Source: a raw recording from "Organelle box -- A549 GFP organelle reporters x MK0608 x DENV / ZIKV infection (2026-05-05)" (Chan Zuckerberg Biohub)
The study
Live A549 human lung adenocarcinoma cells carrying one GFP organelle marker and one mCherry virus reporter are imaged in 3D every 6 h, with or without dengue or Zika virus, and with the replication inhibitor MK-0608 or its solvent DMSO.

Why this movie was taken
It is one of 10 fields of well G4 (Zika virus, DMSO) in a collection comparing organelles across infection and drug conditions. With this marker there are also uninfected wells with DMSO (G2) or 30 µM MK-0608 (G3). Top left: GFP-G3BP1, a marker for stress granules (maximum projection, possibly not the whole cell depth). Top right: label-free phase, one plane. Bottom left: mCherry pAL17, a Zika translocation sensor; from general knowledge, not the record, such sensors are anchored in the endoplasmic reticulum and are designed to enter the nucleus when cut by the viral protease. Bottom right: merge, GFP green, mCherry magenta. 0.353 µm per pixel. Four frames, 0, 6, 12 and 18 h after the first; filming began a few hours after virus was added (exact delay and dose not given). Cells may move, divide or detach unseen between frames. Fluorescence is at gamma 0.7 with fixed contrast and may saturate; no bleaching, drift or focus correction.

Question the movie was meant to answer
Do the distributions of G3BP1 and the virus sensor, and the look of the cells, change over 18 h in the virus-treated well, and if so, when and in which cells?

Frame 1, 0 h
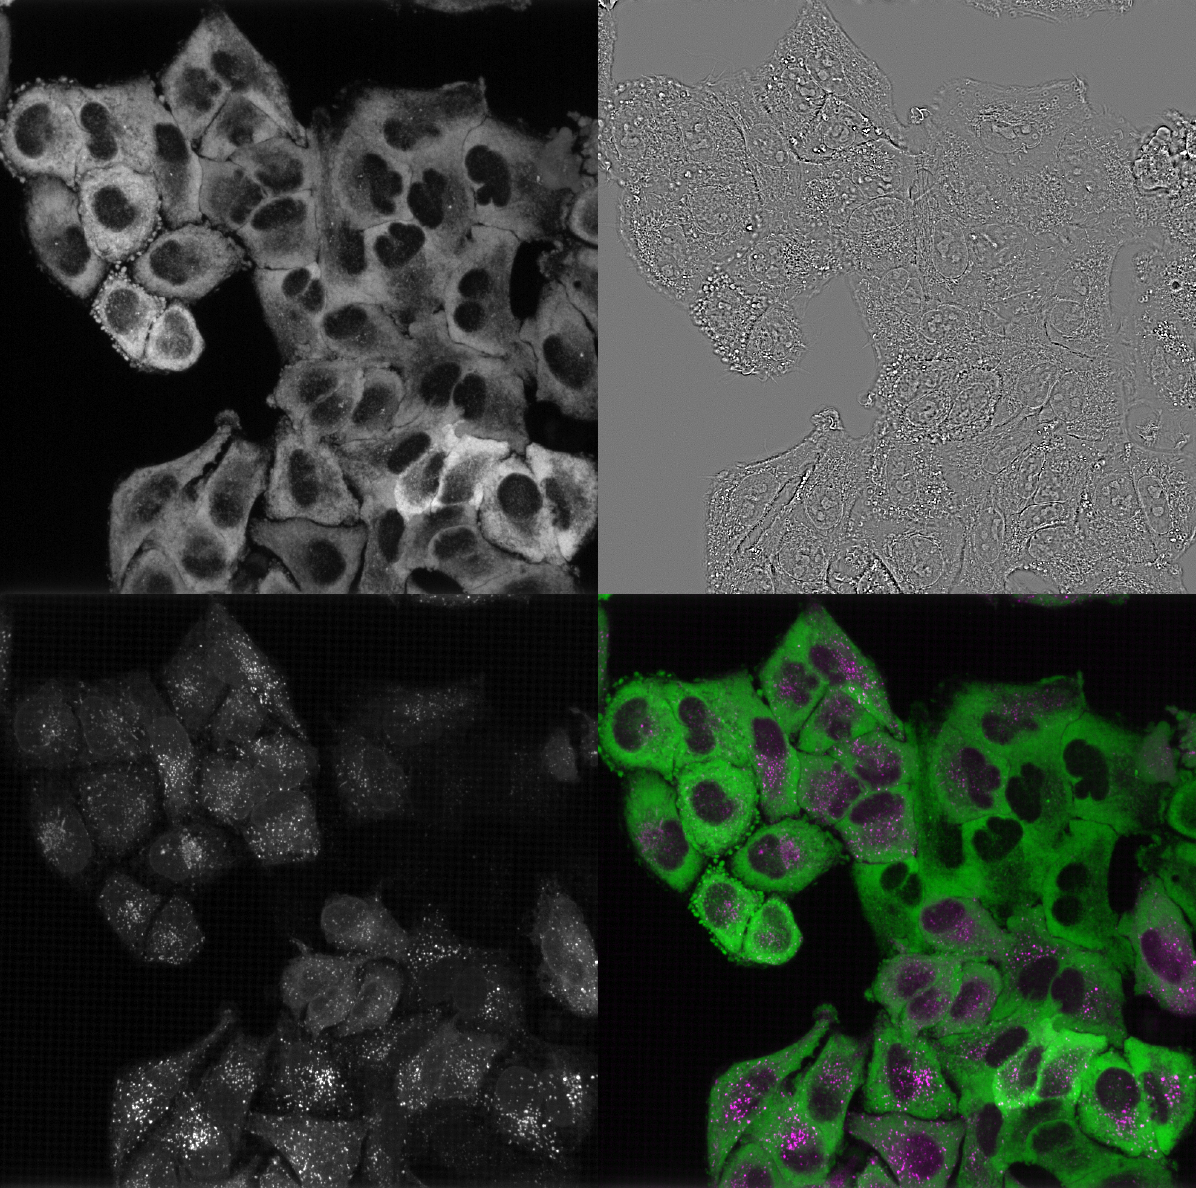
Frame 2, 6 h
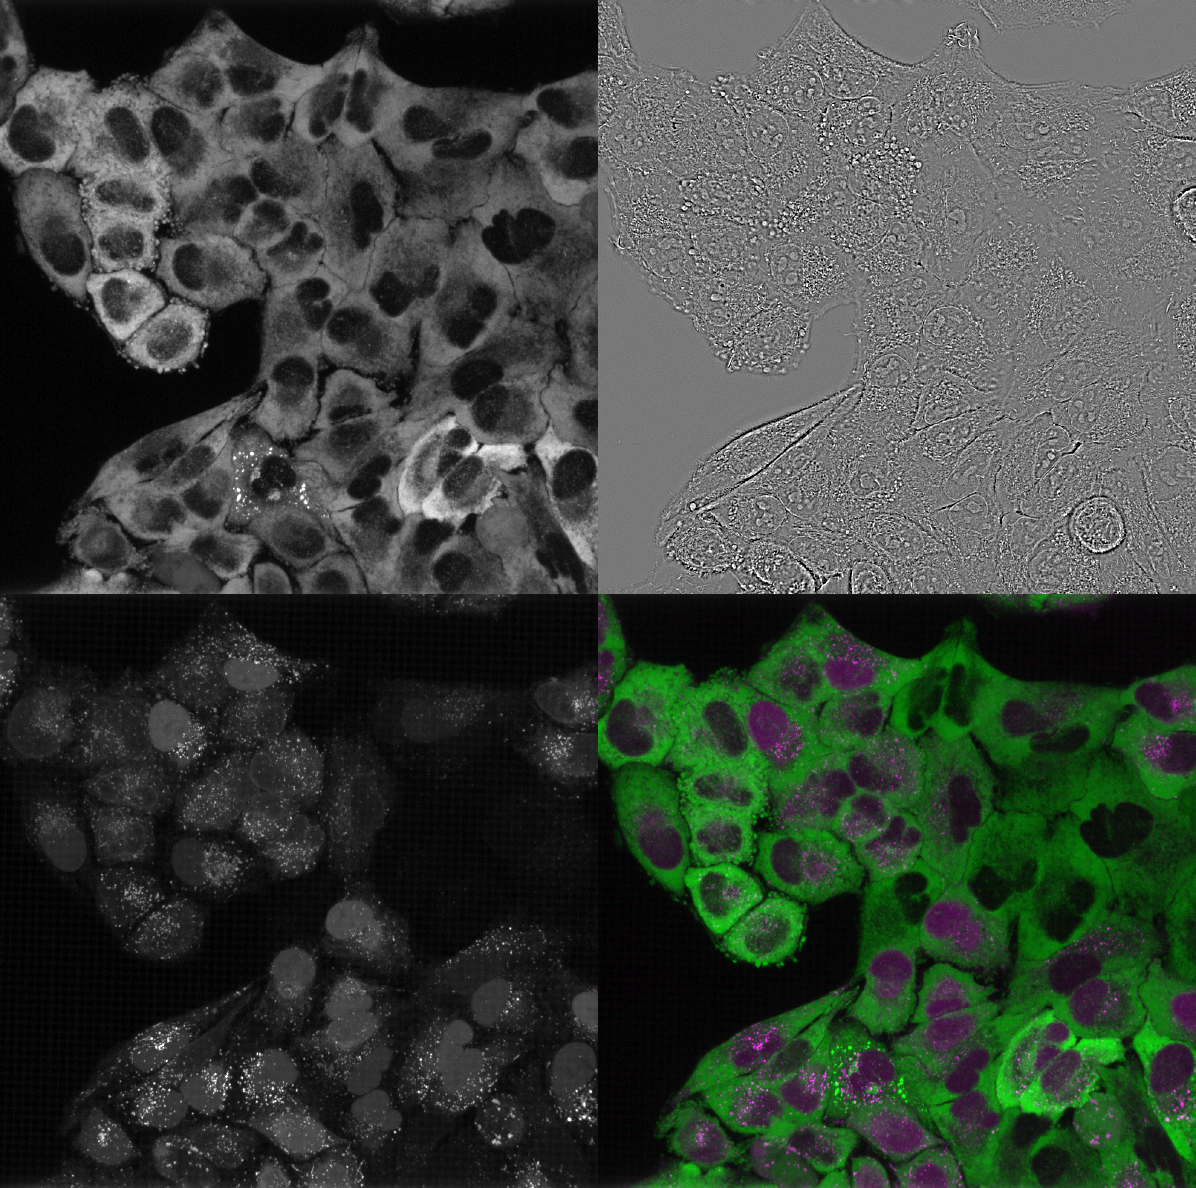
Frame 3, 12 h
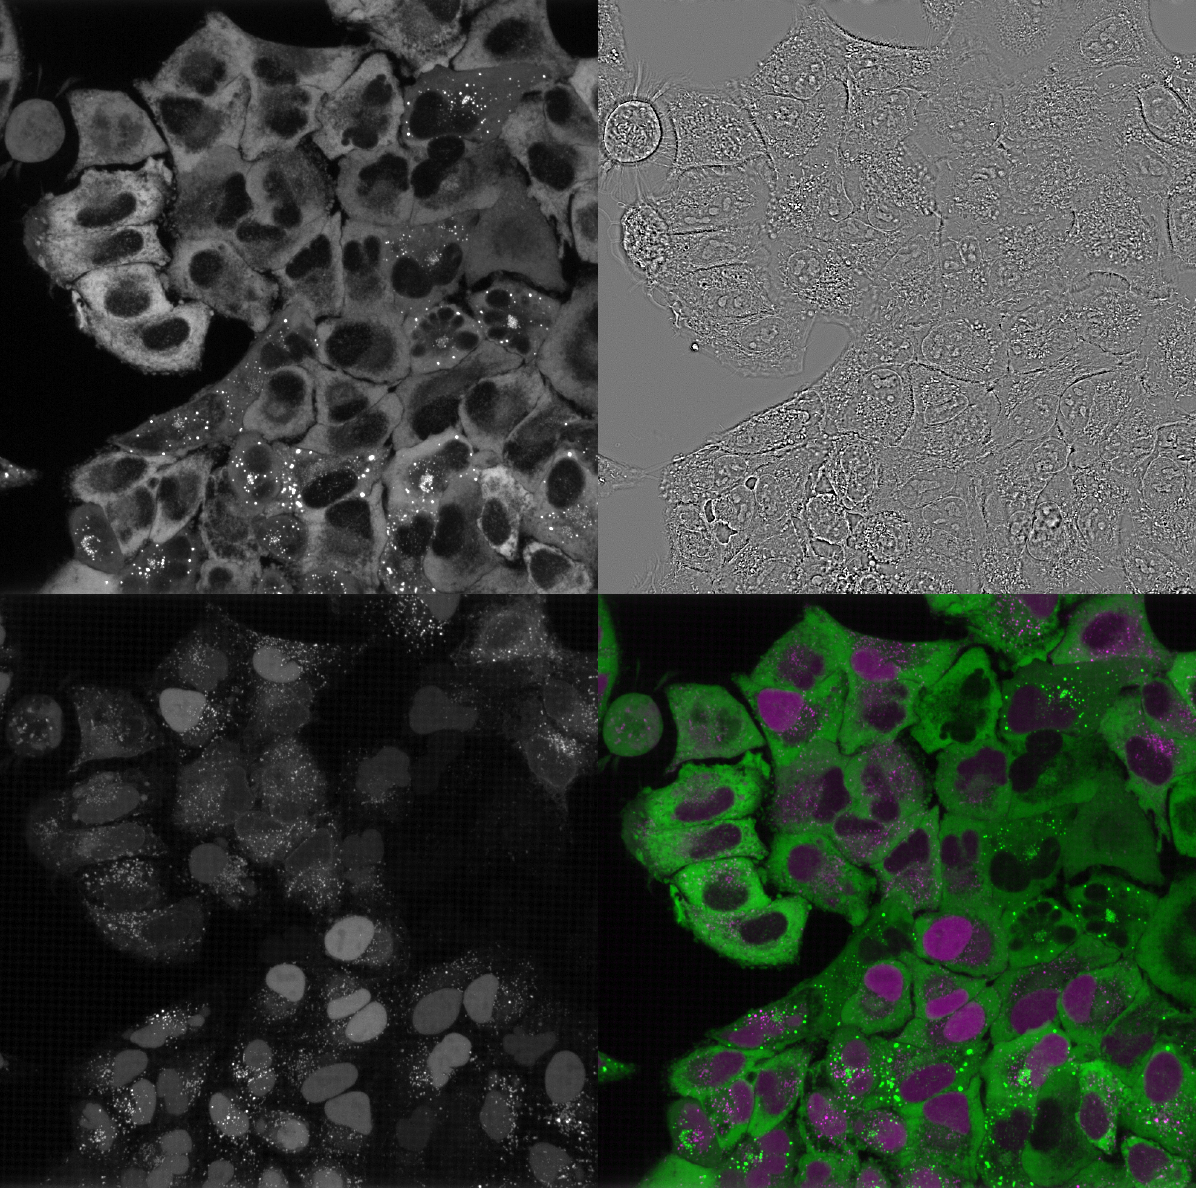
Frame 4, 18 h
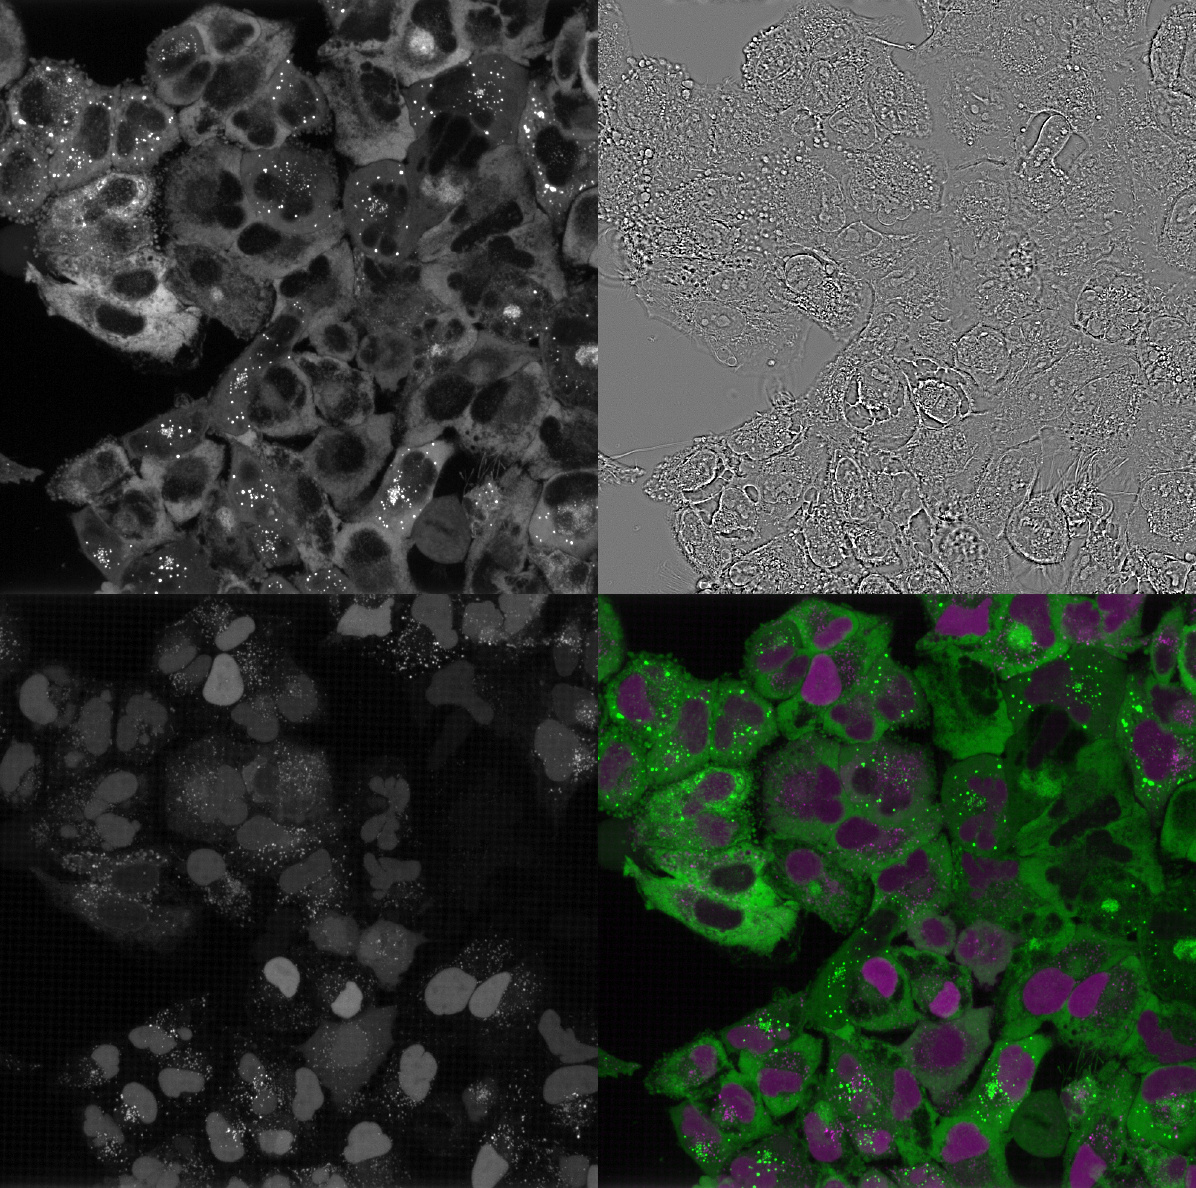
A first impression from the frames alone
Nuclei are flattened or crescent-shaped against a round juxtanuclear zone, and at 18 h the nucleus looks small and displaced in a G3BP1-poor cell. Seen: at 12 h several strongly sensor-positive nuclei cap or are indented by a round zone. At 18 h two neighbouring central cells hold small, bright, off-centre nuclei, with dark G3BP1-poor space around or beside them. Known: Zika builds juxtanuclear ER-derived replication compartments and can cause vacuolation. Inference: a mechanically stiff compartment may push the nucleus aside and exclude G3BP1, and later the nucleus may shrink. If so, nuclear shape in live cells could serve as a label-free stage marker. A lobed A549 nucleus or a swollen vacuole could look similar.

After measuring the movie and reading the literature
Zika-infected nuclei beside a known juxtanuclear zone
In Zika-exposed lung cancer cells some sensor-filled nuclei sit flat-sided or curved against a round zone, but such zones were also scored beside 11 of 15 uninfected nuclei, so the shape is not shown to be caused by infection.

The test that matters most came out against a virus-specific shape. With condition hidden, I scored a G3BP1-dim zone beside 5 of 19 infected and 11 of 15 distinct uninfected nuclei at 18 h; counting G3BP1-bright zones too, 10 of 19 against 11 of 15. Uninfected fields plainly contain bean-shaped or lobed nuclei beside a dim, sensor-speckled area. The scoring is rough and does not show that infection reduces the feature, but it meets the first reader's own refuting condition for a simple stage marker.

What is seen in the main movie is narrower than the title. Three sensor-filled nuclei face a round zone at 12 h, and two neighbouring nuclei look compact and off-centre at 18 h. The separately outlined nuclei are nearly convex, with solidity 0.952-0.979, so they are flat-sided, not crescents. The left one falls only from 133 to 115 µm², and the 84 µm² nucleus cannot be traced securely. Clear crescents occur in two selected cells of field G4_7.

G3BP1 exclusion is mixed. In hand-placed patches the zone was dimmer than cytoplasm in 6 of 8 cell-frames and brighter in 2 of 8, both brighter cases at 18 h. Bright zones were scored in 5 of 19 infected and 0 of 15 uninfected nuclei, but that category was made during scoring. The dark spaces held less sensor than the zone in 4 of 4 cells, yet less G3BP1 in only 2 of 4. Phase edges make vacuoles the likely reading.

Two automatic segmentations pointed in opposite directions and neither isolates nuclei reliably. GFP is a projection, possibly incomplete, and phase is one plane. Projection could place a zone beside a nucleus or soften a lobe, and hand-selected crops could exaggerate crescents. Six-hour gaps hide cell exchange.

The best explanation, inferred, is the known viral compartment occupying the normal juxtanuclear organelle area, with later vacuolation. ER, dsRNA, NS3, Golgi, lamin, z-stacks and infected cells with inhibitor are not available, so identity, cause and pushing are untested. The nearest opened paper, PMC10754076, already shows live perinuclear Zika compartments; PMC6613768 shows G3BP1 at replication complexes. An unopened A549 paper, PMC13288479, may be closer. The record has no paper. A deepened nuclear notch would be the new part, and these four frames do not establish it.

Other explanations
1. Baseline A549 anatomy only. For: dim zones in 11 of 15 uninfected against 5 of 19 infected nuclei. Against: G3BP1-bright zones in 5 of 19 against 0 of 15, and smooth crescents in G4_7. About 25%.
2. A stiff replication compartment pushes the nucleus and excludes G3BP1 (first reader). For: two G4_7 cells have crescents, one looking more curved from 12 to 18 h, and the zone is dimmer than cytoplasm in 6 of 8 hand-placed measurements. Against: brighter in 2 of 8; uninfected cells also have dim zones; main-movie nuclei are nearly convex. Stiffness is unmeasured. Some pushing about 30%; exclusion as a general, virus-specific rule about 10%.
3. A swollen vacuole indents the nucleus. For: vacuole-like spaces lie beside the small nuclei. Against: sensor is higher in the zone than in those spaces in 4 of 4 cells. About 10%.
4. Projection or overlap of lobes or neighbouring cells. Against: sensor and phase show compatible borders in the left cell. It cannot be excluded without z-stacks. About 10%.
Rivals 1-4 are not mutually exclusive.

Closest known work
Nearest opened: PMC10754076 (passages read). Live imaging shows Zika ER clusters converging into perinuclear main replication compartments of 50-300 µm². Same: large juxtanuclear compartment over time. Differs: ER label; no nuclear-shape measurement in passages read. Left as possibly new: whether infection deepens a nuclear notch, which is not shown here.
PMC13517270 (passages read): toroidal compartment adjacent to the nucleus in SNB-19 and HEK293T cells; nuclear-shape words not found. Fixed cells.
PMC6613768 (passages read): G3BP1 localises with Zika dsRNA, NS5 and E in Huh7 cells and sediments with replication complexes. Fixed cells.
PMC9640912 (passages read): a different ER-anchored, protease-cleaved nuclear reporter.
PMC10766649 (passages read): SUN2 and flavivirus replication organelles; no nuclear deformation found by word search.
PMC7381349 (passages read): Zika organelle changes; no matching nuclear-shape result.
Not opened, abstracts only: PMC8699624, toroidal Zika viroplasm and microtubules; PMC13288479, vesicles clustered on one side of the nucleus and aggresomes in A549 cells, the closest cell type. Its figures may show nuclear indentation; not checked.

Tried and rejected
GFP-hole segmentation: median solidity at 18 h 0.850-0.881 infected and 0.902-0.914 uninfected. This would favour a shape effect, but outlines merge nuclei with dim zones, gaps and vacuoles, so it is not used. Infected values were already 0.882-0.913 at 0 h.
Sensor-threshold segmentation: picked perinuclear signal in uninfected G2 wells (19-40 objects per frame), so it does not isolate translocated nuclei. It ran against the claim: at 18 h the fraction with solidity below 0.93 was 0.45-0.61 infected and 0.82-0.85 uninfected; in main at 18 h brighter objects were more convex (rho 0.53). Not used either way.
A check: 0 h outlines flooded the field, and several at 6 and 12 h joined neighbours or cytoplasm.
Condition-hidden scoring: 48 crops, 13 not nuclei, crops 22 and 25 one uninfected cell. One scorer, coarse filtering, granules may unblind, bright category added while scoring; a rough check only. A check gave no output.

